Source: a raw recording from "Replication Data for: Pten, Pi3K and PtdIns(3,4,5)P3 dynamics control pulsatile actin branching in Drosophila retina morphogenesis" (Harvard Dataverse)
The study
The authors film F-actin in developing Drosophila retinas and compare genotypes. The listed movies include wild-type eyes and eyes mutant for the pten3 allele, all with the same actin reporter.

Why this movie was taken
It is one of several wild-type control recordings in a raw collection made for analysis and comparison with mutants; it was not selected to show a particular event. The eye expresses Utrophin::GFP with a Sqh promoter. Grey reports Utrophin::GFP, which labels F-actin; there is no second channel. It is a single panel of 60 frames, 1 min apart, from 0 to 59 min, at 0.085 µm per pixel (1192 by 1192 pixels, about 101 µm across). No stimulus or treatment is stated, nor is the developmental age. Z-stacks were aligned, Gauss-filtered and orthogonally projected in ZEN Blue, so depth is lost and fine detail is smoothed. One linear contrast was applied throughout; brightness can be compared within this movie but not with others.

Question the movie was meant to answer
How, if at all, do the level and distribution of F-actin and the shapes of cells in a wild-type developing retina vary over one hour, as a reference for mutant eyes?

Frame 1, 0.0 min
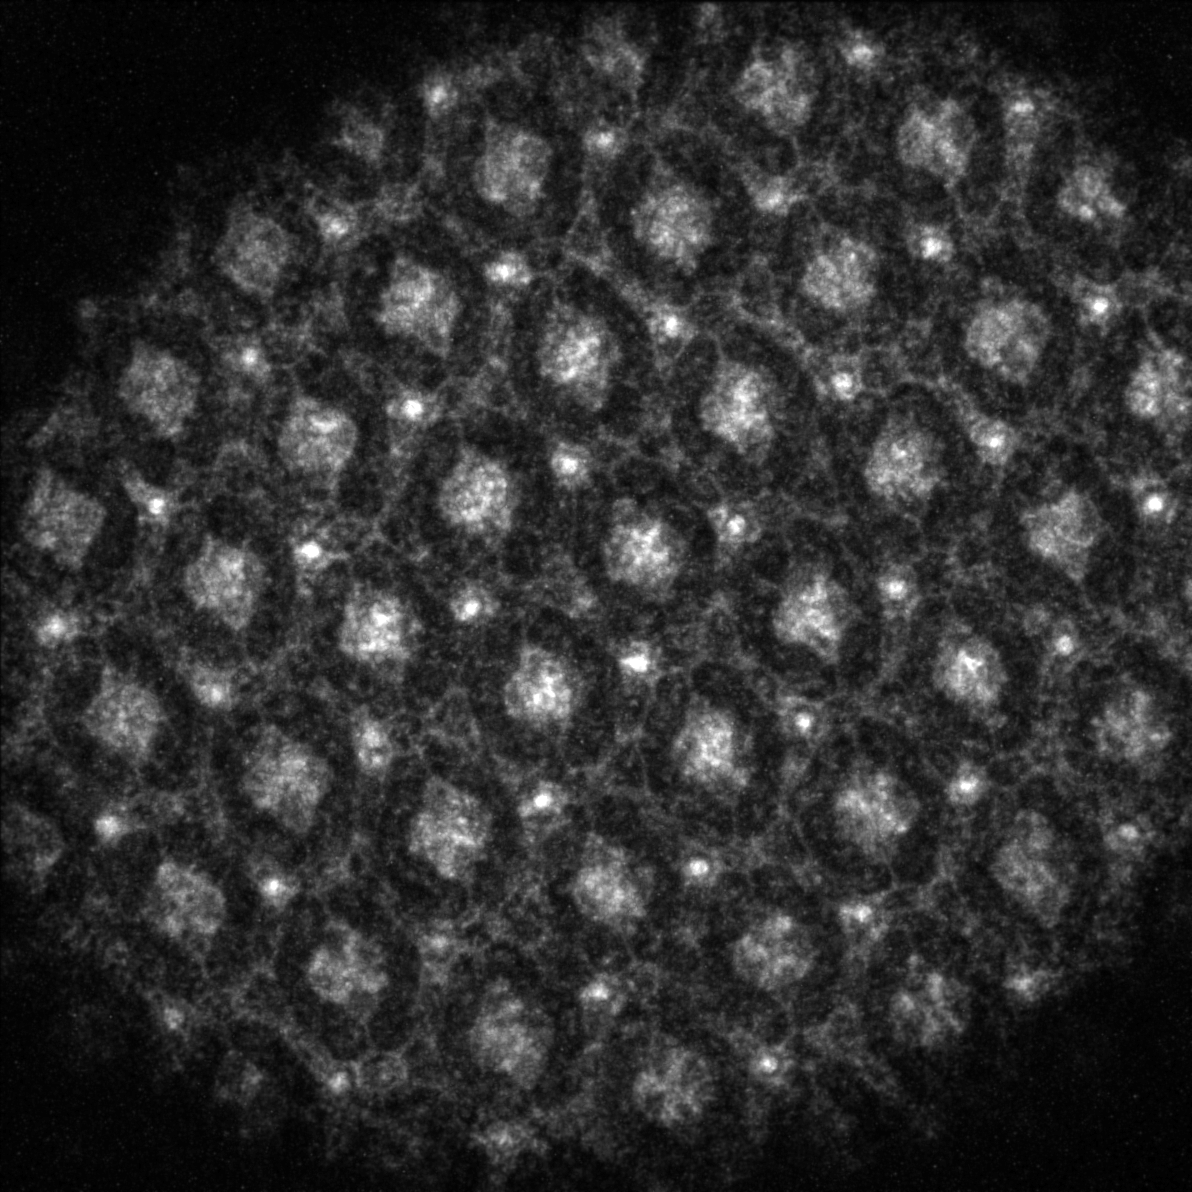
This is a wild-type Drosophila retinal epithelium, probably pupal, in which roughly 40 ommatidia already form a regular hexagonal array about 15 µm apart. Each unit normally has four cone cells above the photoreceptors, two primary pigment cells encircling them, and a shared lattice of secondary and tertiary pigment cells and mechanosensory bristles.

Utrophin::GFP shows F-actin concentrated in the cone-cell region at each ommatidial centre, with brighter streaks inside; because depth is projected, photoreceptor actin may contribute. The surrounding F-actin-poor ring fits the primary pigment cells. Compact, intense foci at alternate corners of the array are most likely bristle groups, while faint strands and a diffuse mesh mark the lattice cells and their contacts. The dimmer rim probably reflects the curvature of the eye.

In pupal eyes, actomyosin at junctions and across apical surfaces generates tension that shapes these cells, and lattice-cell contacts can shorten and lengthen repeatedly within minutes. Pi3K makes PtdIns(3,4,5)P3 and Pten removes it; this lipid influences actin assembly in many cells. The recording therefore sets the normal range against which pten3 eyes can be compared. Basic patterning looks well advanced, but one frame cannot show whether actin is pulsing or contacts are changing.

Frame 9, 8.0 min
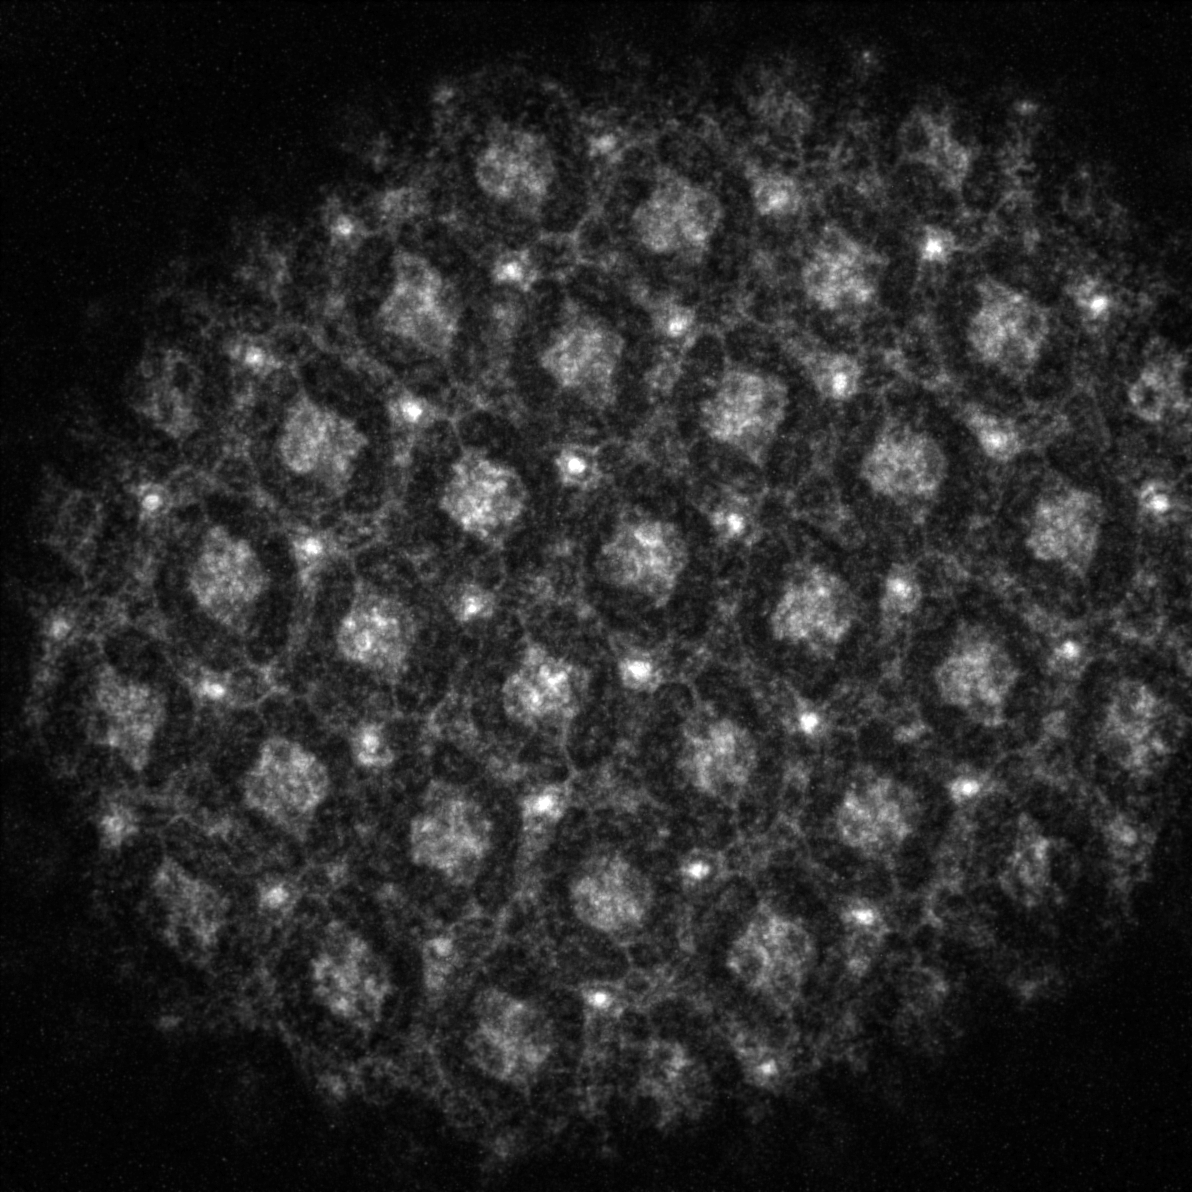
The epithelium keeps its architecture over these eight minutes: the same ommatidia, probable bristle groups and F-actin-poor primary-cell rings hold their places, with no visible cell loss or rearrangement. Stable adhesion across the lattice probably maintains this order.

The apparent fall in cone-region F-actin is not good evidence of disassembly. Central ommatidia lose much of their bright internal streaking, and rim ommatidia fade or become hollow outlines, mostly in one step between 3 and 4 min. Such a synchronous change, strongest where the eye curves away, fits a shift in the depth captured. If the stack moved apically, the rim outlines would be superficial cone-cell contacts, and the lost central signal would lie deeper, in cone cells or photoreceptors. A tissue-wide contraction is less likely, because ommatidial spacing barely changes.

The lattice cells' fine actin mesh varies from minute to minute, which could reflect pulsed actomyosin, but no contact shows a clear cycle of shortening and recovery.

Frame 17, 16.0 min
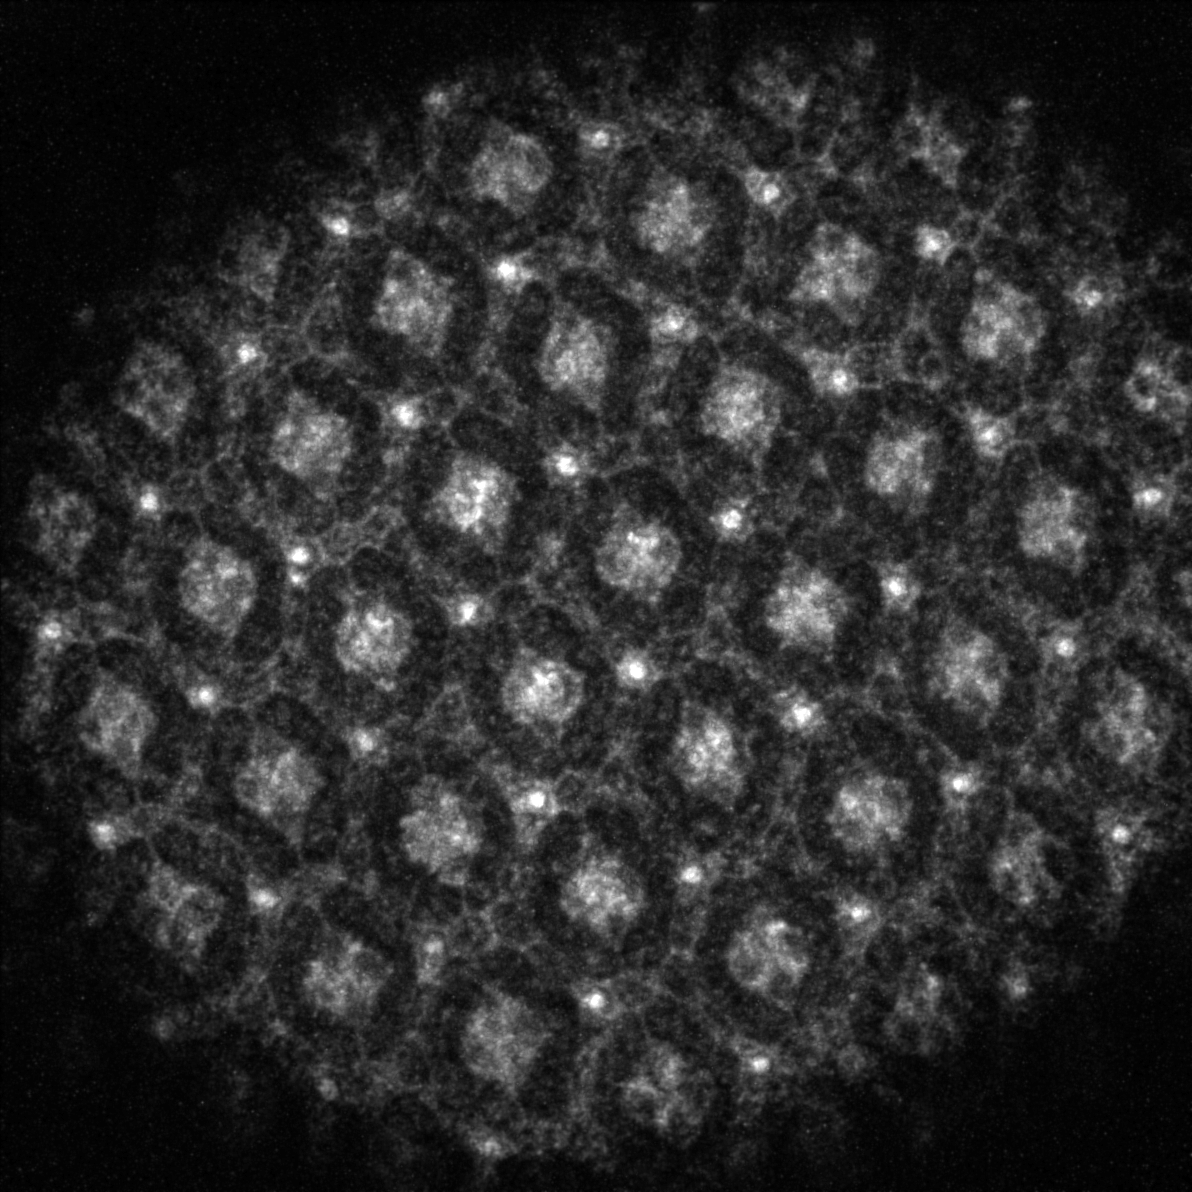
The wild-type retina holds its pattern for another eight minutes. Neighbouring ommatidia, bristle groups and primary pigment cells keep their places, and the whole array drifts together by under 1 µm, so cells are not exchanging neighbours.

Cone-region F-actin partly recovers, and it does so in common: the central ommatidia brighten together by nearly a tenth, rim ommatidia that were faint or hollow fill in again, and the visible area of the eye widens. The lattice cells' average actin stays level. A slow return of deeper tissue into the captured depth explains this better than actin assembly confined to cone cells.

One bristle group now shows two F-actin foci about 2 µm apart, clear at 15 and 16 min. Another group, double for most of the opening minutes, is last double at 9 to 10 min and single by 11 to 12 min. These foci probably contain several actin-rich parts, such as shaft and socket cells, that separate or merge in projection, or a patch of actin in an adjoining lattice cell; division is unlikely.

On one side of the newly double group, lattice-cell mesh rises by about a third at 15 to 16 min while the rest of the lattice does not change. Such a local rise fits an actomyosin pulse, although no contact is seen to shorten.

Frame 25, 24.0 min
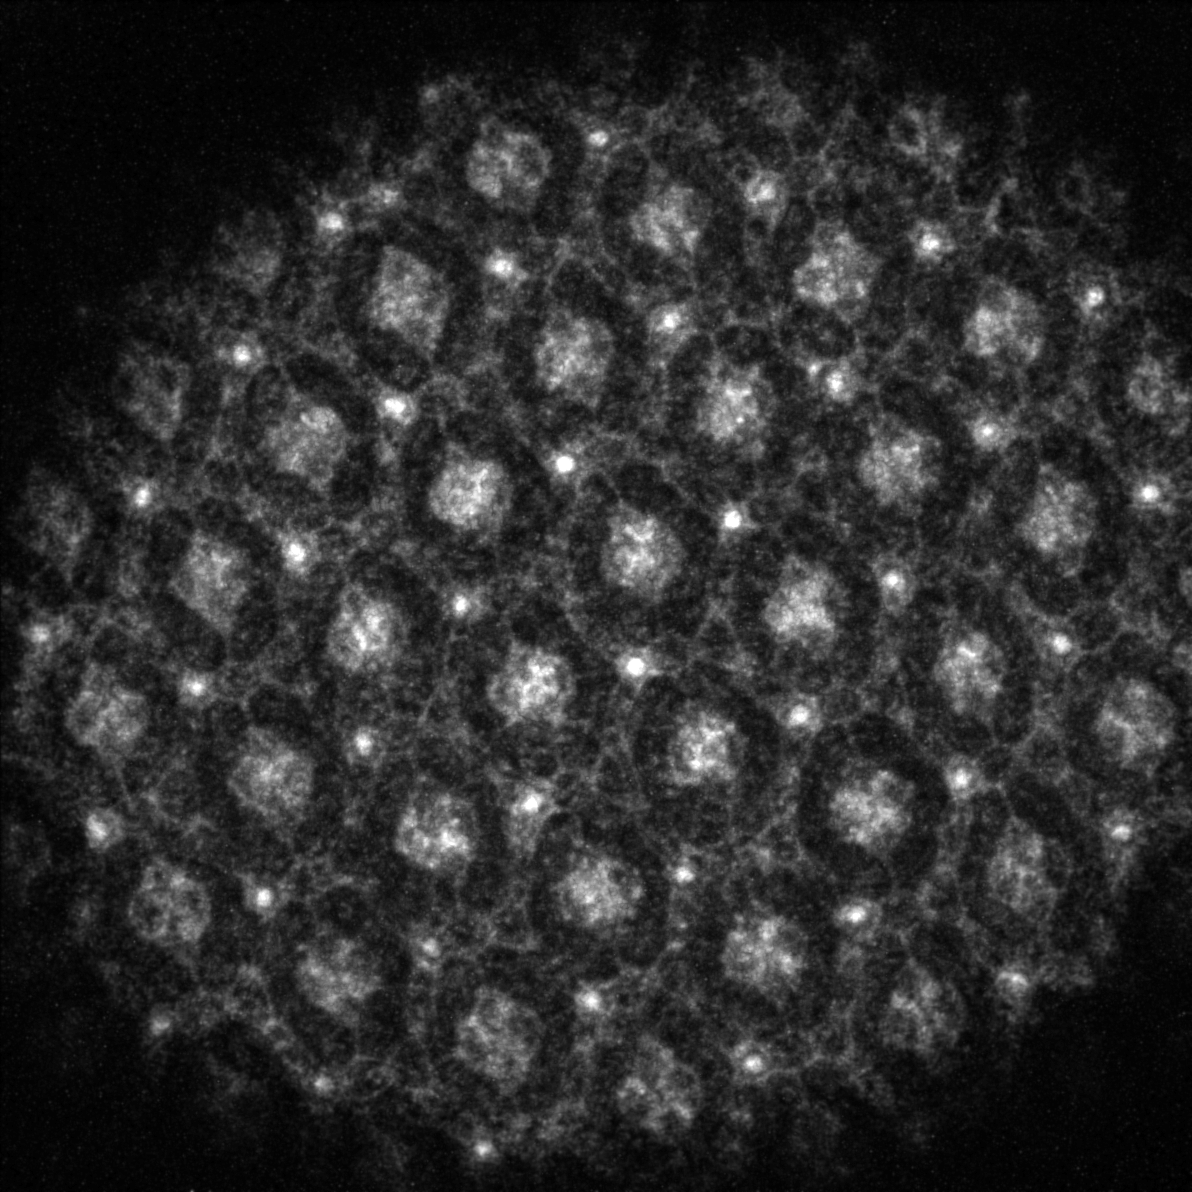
The wild-type lattice again remodels its actin without rearranging its cells: ommatidia, bristle groups and primary pigment cells keep the same neighbours, and left and right ommatidia shift by no more than about 1 µm.

The bristle group with two F-actin foci stays double without a break to about 23 min. Its second focus draws in from 1.9 to about 1.3 µm and has merged with the main one at 24 min. Another group gains a weaker companion about 2.4 µm away, distinct from 21 to 22 min and still present at 24 min. A companion that approaches and merges argues against division; it may be an actin-rich part of the organ moving or overlapping in projection, or actin in a neighbouring lattice cell.

Beside the first group, the dense lattice-cell mesh of 16 min was already back to its former level by 18 min. The rise and fall took only about three minutes and stayed local while average lattice actin held steady, which favours an actomyosin pulse over a change in capture depth. No contact contraction was measured with it.

At the rim, some cone-cell groups dim while others fill in, and one now shows rounded, actin-poor compartments with brighter borders, probably individual cone cells. Central groups hold a steady level, so there is no net tissue-wide actin loss.

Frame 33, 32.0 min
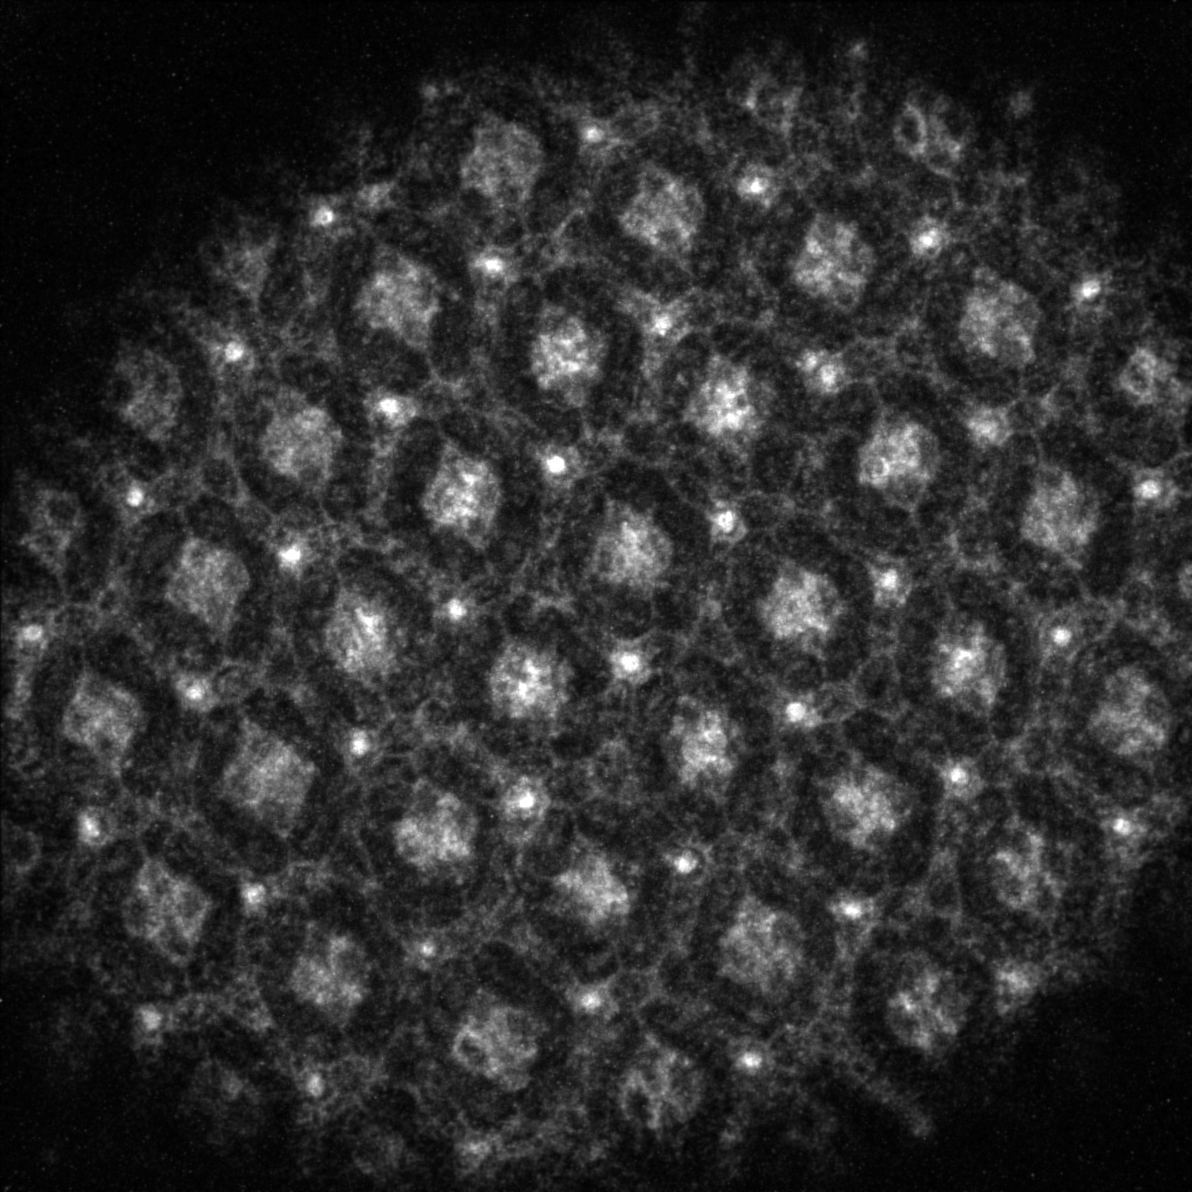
The retina keeps its cell arrangement while F-actin is redistributed inside individual units: ommatidia, bristle groups and primary pigment cells retain their neighbours, and displacements stay around 1 µm or less.

Cone-cell regions change in opposite directions at the rim. At the lower-left rim, one group that had hollow compartments fills in, whereas groups at the opposite rim, far left and lower edge show small actin-poor areas with brighter borders, which lie where the individual cone cells of an ommatidium should be. Several central and left groups also look more angular by 29 to 32 min. Cortical tension may contribute to this, but a different optical depth through the cone cells and photoreceptors could give the same result. There is still no evidence of net actin gain or loss.

The bristle group that gained a companion focus keeps it throughout the interval. The two foci are about 2.3 µm apart at 24 min, weaker at 25 to 26 min, closest at 28 min (about 1.4 µm), and about 2 µm apart again from 29 to 32 min, with a third small spot at 31 min. Approach and separation without any lasting split favour moving or overlapping actin-rich parts over division.

Lattice-cell strands still vary between minutes, without a traceable contact cycle.

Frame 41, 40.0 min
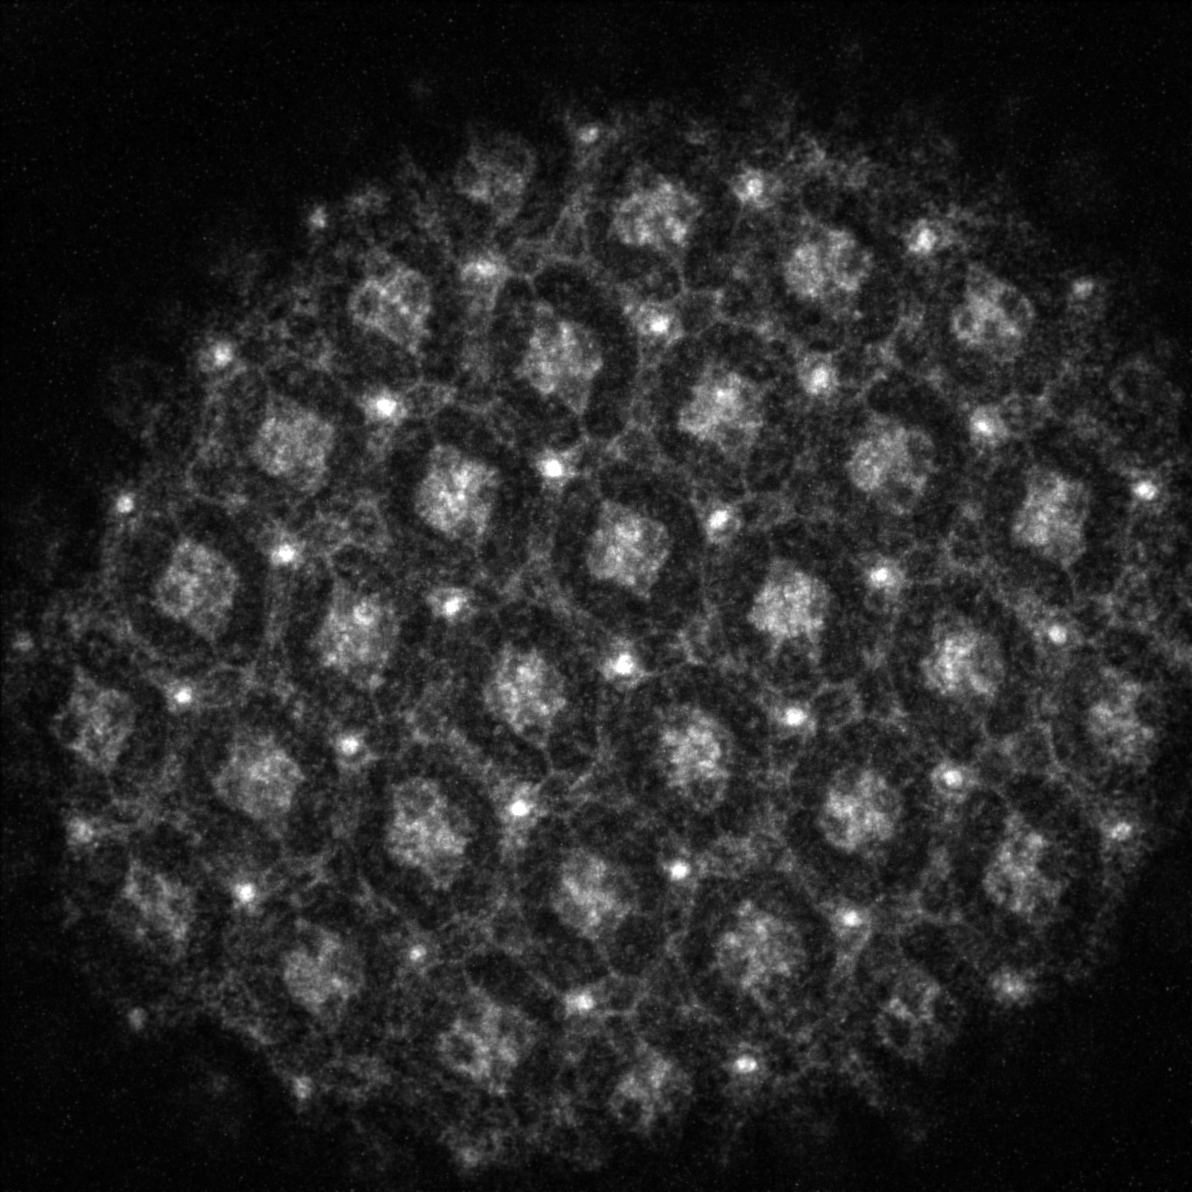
The retina keeps its cells and neighbours in place; the array drifts together by about 1 µm or less. The main change is in how much of the tissue depth is captured. Ommatidia stay steady to 38 min. Then, in the single minute to 39 min, groups around most of the rim fade or vanish together, and the central cone-cell regions jointly lose about a tenth of their actin signal.

The lattice cells' average actin does not change in that step, while their contacts and the outer borders of the primary pigment cells become easier to trace, and small rounded profiles of lattice cells appear beside some bristle foci. This again fits a shift toward the apical surface of a curved eye, where junctional actin lies; a sudden loss of cells or F-actin from the rim is unlikely. Because the ommatidia do not move apart or together in this step, a tissue contraction is unlikely too.

The bristle group that was double at 32 min keeps a companion spot, mostly about 2 µm away, through 37 min and is single at 38 min. The merger comes before the depth shift, so the shift did not cause it. Lattice contacts show no clear contraction cycle.

